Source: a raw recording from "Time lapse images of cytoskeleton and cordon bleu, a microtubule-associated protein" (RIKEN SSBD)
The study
The authors ask how microtubules affect condensate formation and actin assembly by the actin nucleator Cobl (cordon-bleu) at epithelial junctions. They use live epithelial cells and cell-free assays with purified proteins.

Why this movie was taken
It is the control in a set of cell-free TIRF assays that also includes actin with 100 nM Cobl, and actin with Cobl plus 8 uM taxol-stabilized microtubules. Here there is no Cobl and there are no microtubules. Grey is 1 uM rabbit skeletal muscle actin, 20% Alexa Fluor 488-labelled, mixed as monomers into polymerization buffer at room temperature with 0.5% methylcellulose. The glass carries inactivated (NEM) myosin to tether filaments. TIRF shows mainly actin close to the glass. Single panel, 0.16 um per pixel, field 82 um; 91 frames, 10 s apart, 0 to 15 min. The delay from mixing to the first frame is unknown. Lightly smoothed, fixed contrast for this movie (gamma 0.85), no bleach or drift correction; brightness cannot be compared with other movies.

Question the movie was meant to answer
How does actin behave near the glass over 15 min without Cobl or microtubules, as a baseline for the other conditions?

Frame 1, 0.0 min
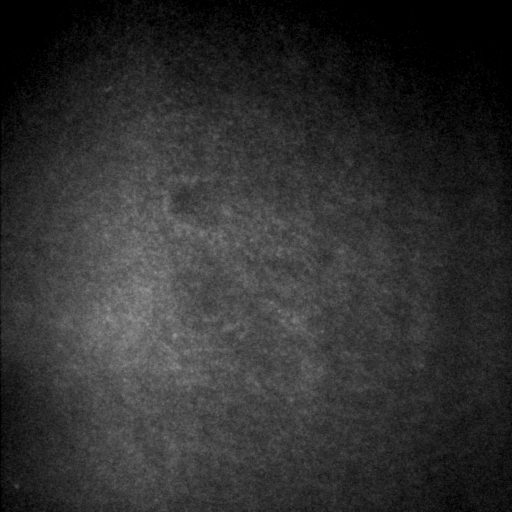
The system is purified muscle actin assembling on its own. Monomers carry ATP and must first form a dimer or trimer, which falls apart faster than it grows, so spontaneous nucleation is slow. Once a nucleus survives, its barbed end elongates readily: from published rate constants, 1 µM actin, well above the barbed-end critical concentration of about 0.1 µM, should add roughly ten subunits per second, or 1.5 to 2 µm of filament per minute. NEM-myosin on the glass binds filaments without walking along them, and methylcellulose crowds them toward the surface. Cobl, whose WH2 domains gather monomers into nuclei, is absent here, so this control asks how many filaments actin makes unaided, and how fast.

At this moment most visible actin appears to be unassembled or in pieces too short to resolve. The labelled actin gives a diffuse, grainy haze, with a few faint specks and short streaks that could be early filaments or monomer stuck to the glass; one frame cannot separate these. The broad gradient across the field probably reflects uneven illumination, not a local actin pool. Because the mixing delay is unknown, some nucleation may already have happened. Growth of distinct lines from here would mark filament elongation.

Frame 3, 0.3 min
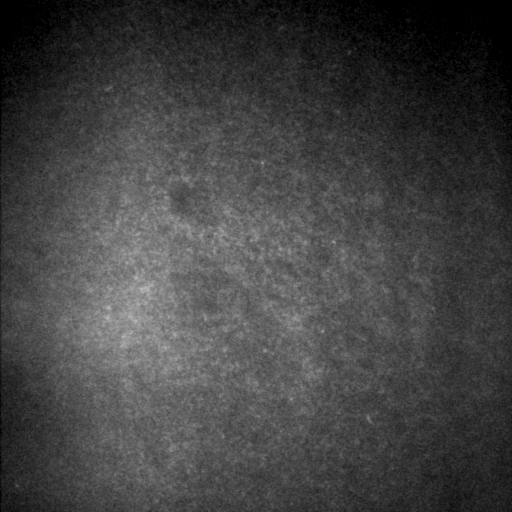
Actin is only beginning to gather at the glass, and no filament can yet be seen lengthening. The haze brightens markedly, by about 40% over these 20 seconds and across the whole field, far more than the few visible pieces could account for. Labelled monomers and short oligomers may be accumulating near the surface, but settling focus or illumination could do the same and is at least as likely for so fast and general a rise.

A few new specks appear, and some hold their place for 10 seconds, as expected of short actin pieces caught by NEM-myosin, though stuck aggregates would look alike. One short curved streak, about 1.5 µm long, is new in the latest frame. At the expected barbed-end rate, a filament gains only about 0.3 µm in 10 seconds, so this one probably formed earlier in solution and landed, pressed down by methylcellulose. If so, some nuclei had already survived before or near the start of recording. The streak seen toward the upper left from the beginning stays put at just over 1 µm without growth, so it may be stuck material or a filament with a blocked end.

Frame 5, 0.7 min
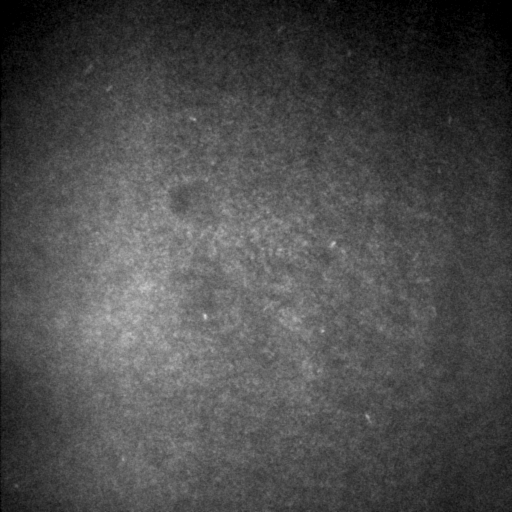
Short actin assemblies are now collecting and being held on the glass, the first reasonable sign that some nuclei have survived without Cobl. Two sites support this. A speck right of centre stays a point until 0.5 min, then becomes a brighter rod about 1 µm long. Another, below centre, appears at 0.5 min and is brighter and slightly elongated 10 seconds later. Barbed-end growth could add about 0.5 µm in 20 seconds, so elongation is plausible, but more of a filament lying down into the TIRF layer would look similar.

The curved streak noted earlier keeps its place but straightens, with at most a few tenths of a micrometre gained, as a short filament held by NEM-myosin might while its free part fluctuates. The upper-left streak seems to change angle around a fixed position, which favours a tethered filament over inert stuck material. New rods elsewhere probably landed from solution. They remain few within a haze that is still brightening, though less steeply than before, consistent with slow spontaneous nucleation leaving most actin unassembled.

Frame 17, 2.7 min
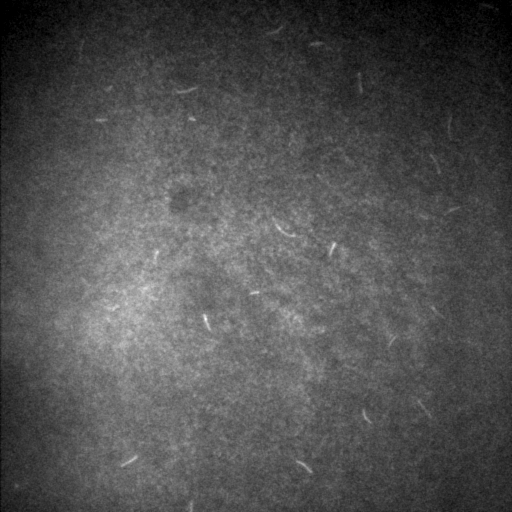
Actin has moved into clear elongation: the few nuclei that survived are adding subunits, while new filaments keep appearing. The piece below centre grows from about 1 to nearly 3 µm over two minutes, and the curved filament near the centre from roughly 2 to 5 µm after its appearance near 1.0 min. This sustained lengthening makes true polymerization much more likely than filaments merely settling flat, which I could not exclude at 0.7 min.

Rates of roughly 0.6 to 1.8 µm per minute reach the expected barbed-end speed but often fall below it, perhaps because of tethering or loss of active monomer. Below centre, the upper end stays anchored while the lower advances, so the lower is probably the barbed end.

Visible filaments rise to roughly two dozen, by new nucleation, landing from solution, or both. All look unbranched, and the persistent haze suggests much actin remains unassembled. Toward the upper left, the streak present from the start is still only just over 1 µm long, so its end may be blocked or paused. A neighbour that appeared at about 1.7 min has grown slowly, from about 1 to 1.6 µm.

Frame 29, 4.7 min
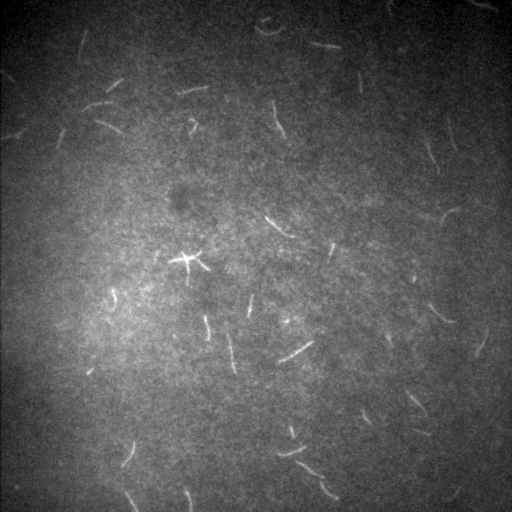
Actin is still polymerizing without Cobl: tethered filaments lengthen while others keep arriving, raising the visible number from roughly two dozen to about 40. One filament near the centre swings around a tether, then grows from about 1.5 to 4 µm. The piece below centre grows to about 4 µm and then stops abruptly near 3.8 min while neighbours continue, so its barbed end was probably blocked rather than starved of monomer. The opposite happens toward the upper left: the streak that stayed near 1 µm until about 2.8 min starts to grow and reaches about 3 µm, and its neighbour about 4.5 µm. In other TIRF assays, barbed ends grow steadily with occasional pauses [PMC4375888].

Several newcomers appear already about 6 µm long within 20 seconds, when growth could add only about 0.6 µm. They probably assembled in solution before landing, so surface counts do not measure nucleation alone.

Left of centre, a bright star comes together in steps between 3.7 and 4.2 min. A short rod appears first and remains as the star's downward arm. A bright core with new arms shows at its upper end by 4.0 min, too quickly for growth. A separate filament about 2 µm long, lying to the right since 3.7 min, then shifts over and joins as the lower right arm. A preformed cluster was probably settling on the glass and gathering a loose neighbour, perhaps around an aggregate or stray myosin. With no branching factor listed, its arms are unlikely to be true branches.

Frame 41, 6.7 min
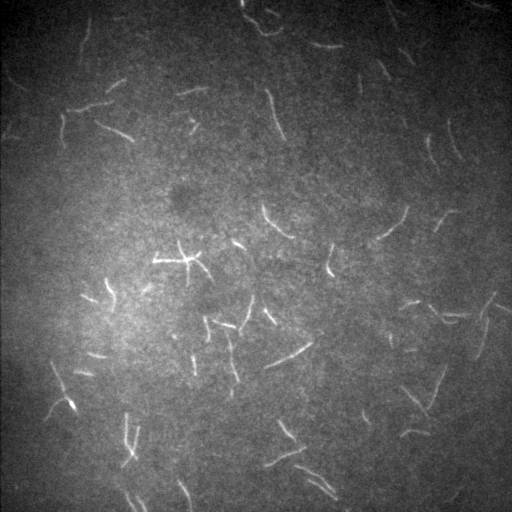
Actin is still in net growth without Cobl, and elongation has not clearly slowed, so free monomer is probably still well above the critical concentration. Filaments near the centre and toward the upper left add about 2 to 3 µm in two minutes (1 to 1.5 µm per minute). The curved central filament grows only at its upper end, probably the barbed end. Individual ends start and stop: a filament right of centre that had hardly lengthened since about 3 min resumes near 5 min at roughly 1.1 µm per minute, while the piece below centre stays arrested. Pausing of single ends fits this better than a shortage of monomer, which would slow all of them.

Short pieces that were mere specks left of centre at about 5 min become rods near 3 µm long at a similar rate, so young filaments are still joining the population. It now numbers roughly 60.

Three arms of the star lengthen while two do not, as expected if a gathered cluster holds filaments of mixed polarity, since pointed ends tethered by NEM-myosin grow slowly and only briefly [PMC4375888]. The V-shaped pair toward the lower left arises when a filament already about 7 to 8 µm long lands across a growing one, and a bright-knotted, two-tailed assembly arrives equally abruptly. These look like captured or overlapping filaments, not branching.

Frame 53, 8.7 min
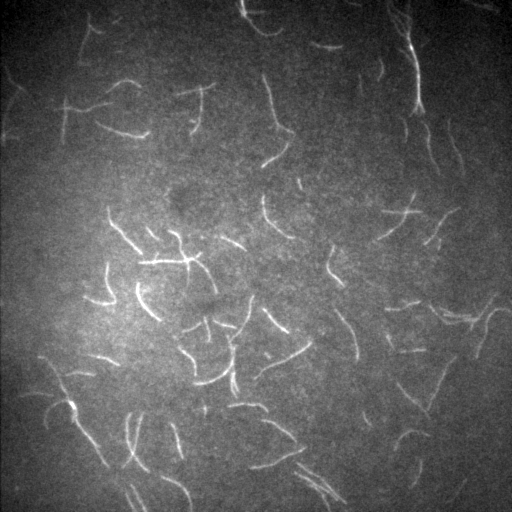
Actin is still polymerizing without Cobl, with little sign of monomer depletion. A short filament just right of the star goes from about 2 to 4.5 µm and another near the centre from 3 to 5.5 µm, roughly 1.2 µm per minute as before. The central curved filament again extends only at its upper end, supporting that as its barbed end.

Larger preformed actin now also reaches the glass. Within 20 seconds a frayed bundle over 15 µm long appears toward the upper right, and the knotted assembly gains a tail about 8 µm long, both far too fast for growth. Methylcellulose probably bundled filaments by crowding before capture. The bundle's lower end then advances slowly and splays, suggesting several filaments elongating there.

More apparent forks form, but their histories argue against branching: left of centre, one filament grows until it meets its neighbour; below centre, a filament several micrometres long lands across another. Visible structures number perhaps 70 to 80, increasingly overlapping.

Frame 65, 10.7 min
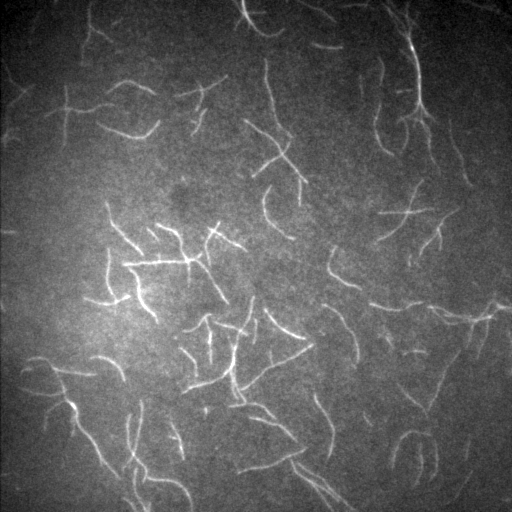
Actin is still polymerizing at an almost unchanged rate, so its monomer pool is probably well above the critical concentration. Two arms of the star and a filament near the centre each gain about 2 to 2.5 µm (1 to 1.3 µm per minute), while the star's downward arm again stays put. The central curved filament again extends at its upper end.

Delivery from solution has become conspicuous. A filament about 14 µm long lands between 9.7 and 10.0 min across two others above the centre. Another, below and right of centre, first shows a short segment at 10.3 min, then more than 11 µm at 10.5, as expected of a filament settling progressively into the TIRF layer.

Growing filaments also run into neighbours, making a loose, unbranched mesh. Below the star, a newly landed piece aligns with the arrested filament and the overlap brightens, probably through methylcellulose crowding, though end-to-end joining is possible. Toward the upper left, two filaments that had met nearly end to end since about 8 min part again at 9.7 min and stay apart. They were separate pieces before they touched, so this need not be breakage; it suggests that end contact can look like one continuous filament without annealing.

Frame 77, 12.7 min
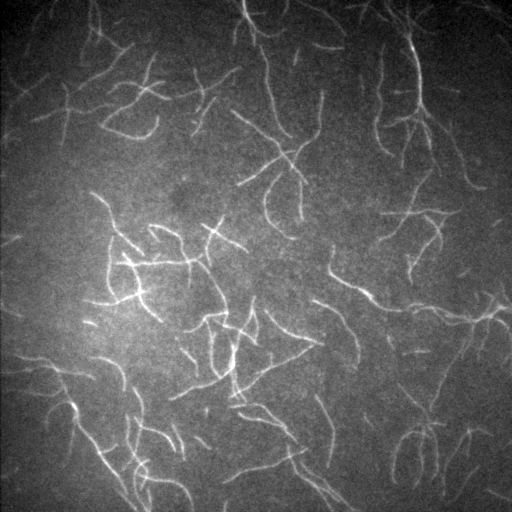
Actin keeps elongating without Cobl, and monomer is still not limiting: filaments left of the star, above the centre and below it each gain about 2 to 3 µm (1 to 1.5 µm per minute), much as before. The central curved filament again extends from its upper end, while the star's downward arm stays put. The star's left arm, however, stops near 11.7 min after almost eight minutes of steady growth. Because neighbours continue, its end was probably blocked, paused or damaged.

As the mesh fills in, growing ends increasingly meet other filaments. One crosses the star's left arm and continues, while another curves down until it reaches the bundle below the star. Both make junctions that resemble branches only in a single frame.

Right of centre, two separate filaments become continuous by 11.7 min, with a brighter stretch near the join. Each had been growing toward the other at a little over 1 µm per minute, so two probable barbed ends met. Actin anneals barbed to pointed end, so growth past each other into an antiparallel overlap, held together by methylcellulose, is much more likely than end-to-end joining.

Solution-grown filaments still land: toward the upper left, one about 12 µm long appears by 11.0 min, and another of nearly 15 µm drops across two earlier ones by 11.7 min, leaving a star-like crossing made by landing alone.

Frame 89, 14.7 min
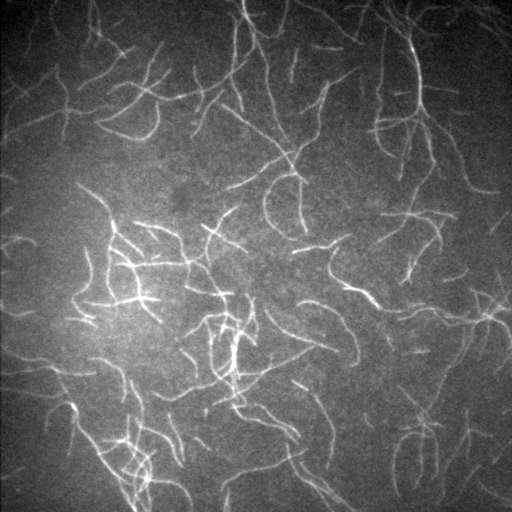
Actin ends the recording still in net polymerization without Cobl. Filaments left of the star, above the centre and right of centre each gain about 2 to 2.7 µm in two minutes (1 to 1.4 µm per minute), so monomer is still not clearly limiting. The star's left arm remains arrested. The central curved filament's upper end reaches the crossing filaments above it by about 14 min and can no longer be followed. Below and right of centre, a speck first seen at 13.3 min swivels, as if held at one point by NEM-myosin, while becoming a rod of nearly 3 µm, so new short filaments are still joining the surface.

Capture adds more abruptly. At 13.2 min a filament about 6 µm long lands from the end of the star's static downward arm across its lower right arm, making new junctions by contact. Filaments roughly 10 to 15 µm long appear within 20 seconds above the centre, right of centre and, in the last frames, at the left. Another lands by 13.3 min across the tangle around the V-shaped pair.

The bundle below the star brightens by nearly half in a single 10-second step at 14.3 min, so another filament probably settled along it, aligned by methylcellulose. At the earlier right-of-centre join, the bright stretch lengthens and a tip diverges, as expected if both ends grow on past each other.

The baseline is therefore slow accumulation of mostly individual, unbranched filaments with scattered bundles.

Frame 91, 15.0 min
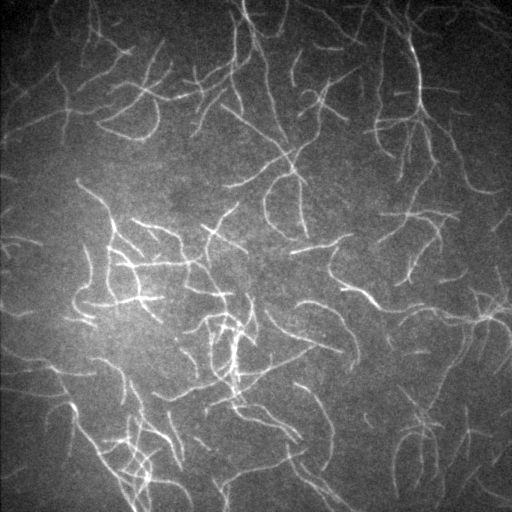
Actin is still elongating without Cobl as the recording ends. Over 20 seconds, free tips such as the lower end of the straight filament beside the central curved one advance only a few tenths of a micrometre, consistent with the earlier rate but too little to measure it again.

Capture dominates the visible change. Above and right of centre, a filament first crosses an existing one as a short arm by 14.8 min, then shows a hooked continuation on the other side 10 seconds later, for roughly 9 µm in all. It probably settled progressively into the TIRF layer. Toward the top, another several micrometres long appears by 15.0 min alongside an existing filament, again too fast for growth.

Below and right of centre, the short swivelling rod shifts bodily by about half a micrometre toward the end of a longer filament, narrowing the gap between them from about 1.3 to 0.7 µm. A dim break is still present, so the two look aligned but are not shown to have joined. The rod is probably still moving on a single tether.

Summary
Purified actin polymerizes spontaneously: unstable nuclei form slowly, survivors elongate mainly at barbed ends, and NEM-myosin and methylcellulose hold filaments near the glass. At 0.0 min actin is mostly an unresolved haze, which brightens strongly in the first minute, perhaps partly from settling focus or illumination. Short assemblies appear by 0.7 min, and about two dozen filaments are visible by 2.7 min, some clearly lengthening. Numbers reach about 40 at 4.7 min, 60 at 6.7 min and perhaps 70 to 80 at 8.7 min; later overlap makes counting unreliable.

From about 6 min, clearly growing filaments usually add about 0.7 to 1.4 µm per minute, most near 1.1, without obvious slowing to 14.7 min, so monomer probably stays well above the critical concentration. Single ends nevertheless pause, resume or stop while neighbours grow. Actin also arrives preassembled: a star-like cluster that comes together between 3.7 and 4.2 min, a bundle over 15 µm long by 8.7 min, and long filaments throughout the later minutes. By 15.0 min growth, capture and crowding have produced a loose mesh with scattered bundles. Apparent forks whose history could be followed arose by landing, crossing or contact, not branching.

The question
Without Cobl or microtubules, actin near the glass goes from almost no resolved filaments to a sparse, mostly unbranched mesh in 15 min. Sites of assembly are scattered, elongation is steady but uneven, and some bundles form unaided. The movie answers this qualitative question clearly: 0.0 and 2.7 min show the slow start, 6.7 min the separate filaments, and 12.7 and 15.0 min the mesh. The two other control recordings end with a similar total length of visible filament, so the baseline looks repeatable. The movie answers only partly how fast actin nucleates, because landing inflates surface counts, mixing delay is unknown and late filaments overlap. It cannot show by itself what Cobl or microtubules change. Occasional clusters mean that a star or bundle alone would not demonstrate Cobl activity.

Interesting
1. Ends stop and start individually. Two filaments right of centre and toward the lower right remain roughly 2 to 3 µm from 2.7 to 15.0 min. The piece below centre stops abruptly near 3.8 min and the star's left arm near 11.7 min, while another filament right of centre pauses from about 3 to 5 min and then resumes. Barbed-end pauses are known from other TIRF assays [PMC4375888]; capping by trace protein, photodamage or obstruction by NEM-myosin could cause the lasting stops. Lack of growth is fairly certain; the cause is not. Test with repurified actin, lower light and less myosin.

2. The star is gathered, not branched: its first visible rod becomes the downward arm, and a separate filament shifts over to become another arm. Several arms then lengthen while the downward one stays put. Mixed filament polarity could explain this, since pointed ends tethered by NEM-myosin grow slowly and only briefly [PMC4375888], as could blocked ends. Two-colour pulse labelling would locate new growth; filtered or ultracentrifuged actin would test for aggregates.

3. Bundles form without a listed crosslinker. The thickest, below the star, brightens gradually from about 9 to 13 min and then by nearly half in one step at 14.3 min, probably as another filament settles along it. Methylcellulose crowding is likely, as it bundles actin above about 0.2% in other work [PMC2443286]. Right of centre, two growing ends meet and overlap, so annealing is unlikely there; toward the upper left, two filaments in end contact later part. Varying methylcellulose would test bundling; mixing two colours of preformed filaments would distinguish side-by-side overlap from annealing.

